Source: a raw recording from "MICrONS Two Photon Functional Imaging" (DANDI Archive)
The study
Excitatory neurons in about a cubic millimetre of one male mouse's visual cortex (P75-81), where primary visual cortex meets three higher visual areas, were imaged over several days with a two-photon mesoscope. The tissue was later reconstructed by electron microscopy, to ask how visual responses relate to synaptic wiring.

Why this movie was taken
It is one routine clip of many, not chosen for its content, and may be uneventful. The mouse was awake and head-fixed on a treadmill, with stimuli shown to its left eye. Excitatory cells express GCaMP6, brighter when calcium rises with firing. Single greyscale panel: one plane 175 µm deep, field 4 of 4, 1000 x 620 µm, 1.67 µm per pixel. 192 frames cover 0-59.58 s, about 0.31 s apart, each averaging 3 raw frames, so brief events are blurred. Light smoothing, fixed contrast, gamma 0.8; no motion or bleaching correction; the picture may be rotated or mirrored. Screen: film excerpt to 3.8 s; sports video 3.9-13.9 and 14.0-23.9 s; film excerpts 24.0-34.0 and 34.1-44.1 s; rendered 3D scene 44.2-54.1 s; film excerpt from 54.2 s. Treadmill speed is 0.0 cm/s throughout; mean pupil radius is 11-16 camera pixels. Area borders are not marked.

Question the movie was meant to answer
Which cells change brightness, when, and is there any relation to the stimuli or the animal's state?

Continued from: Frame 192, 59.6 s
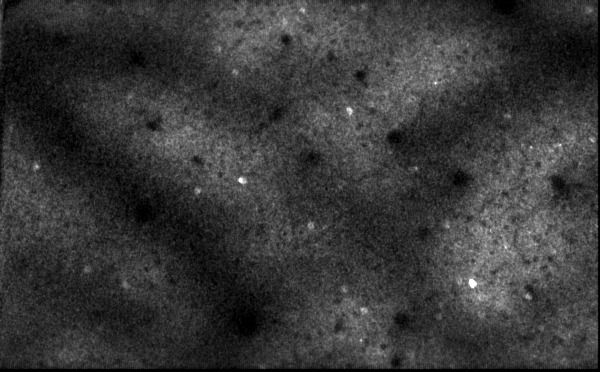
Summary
Layer 2/3 pyramidal cells combine visual, local and long-range input. Firing lets in calcium, which GCaMP6 reports with a fast rise and slow decay. In this movie, two kinds of activity overlapped. Neuropil, which pools signals from many axons and dendrites (PMC5519560), rose and fell together across separate patches over a twofold range, with high points near 3, 10, 19, 29, 36.5, 43, 49 and 53 s, and troughs near 15, 21-23, 34, 39, 46 and 51.8 s. The number of active somata followed it closely, from well over 100 near 3 s to about ten near 15 s: a long decline that began before the first sports clip and continued through it. Within these waves, changing sets of somata fired: cells filled within a frame or two, then thinned to rings over 1-2 s, often while neighbours did the opposite. The network ended fairly quiet, with a few cells still saturated. The later rebounds argue against steady bleaching as the cause of dimming. Lateral movement stayed below half a micrometre and vessels and nuclei kept their outlines, so focus movement does not explain the changes.

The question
The movie answers this partly. It clearly shows which cells change and when: the bright somata at 0.0, 13.4, 30.9, 45.5 and 59.6 s are largely different, and activity turns over within clips as well as between them. The link to stimuli is only suggestive. Rises at 24.0-25.3 and 34.3-34.6 s fit film-onset responses, but there was none after 3.9, 14.0, 44.2 or 54.2 s, and bursts began about 3-4 s into two clips (17.5-18.4 and 47.1-47.7 s). A rise as large as that at 34.1 s follows nearly a fifth of arbitrary moments, so it could be chance; the one at 24.0 s is rarer, about 3%. No clip visibly repeats, so tuning cannot be tested. Running is excluded. Pupil size, averaged over 3 s, shows no consistent relation: it widened with the bursts at 19 and 28-30 s, but was small during the high activity near 3 and 43 s and fairly wide during the quiet after 54 s. Brief arousal changes cannot be excluded.

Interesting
First, shared waves recur about 4-10 s apart, without a regular period, in a still mouse. Its pupil was small, at or below the low end of another recording from the same session. In other mice, small pupils go with stronger low-frequency cortical rhythms (PMC5105162), so these waves may belong to quiet wakefulness, with clip content modulating them. I am confident of the waves, not of their cause. Repeated clips, a grey screen and pupil size at full time resolution would separate these.

Second, the waves are not all alike in space. The burst at 19 s raised neuropil by about 70% in the large patch and across its vessel shadow but by only about 20-40% in the lower-edge, left and central-left tissue, whereas the rise to 43 s was nearly equal everywhere. The first could be drive to one part of the visual map or one area, the second a more global change. I am confident of the difference; retinotopic maps and area borders would test the cause. A tight central-left group also fired together in two films, at 29 s and 40.6 s, yet two touching members parted at 32 s. Shared tuning or wiring could explain this, and the matched electron microscopy could test it.

Third, a lower large-patch soma, close to background for the first 44 s, fired from 44.6 s and again at 47.7 s, returned nearly to background by 51.2 s, then stayed near saturation from 51.8 to 59.6 s with one dip. Its quiet start and earlier recovery argue for repeated bursting rather than poor calcium clearance in an overexpressing cell. I am fairly confident. Spike inference and repeated clips would show what drives it.

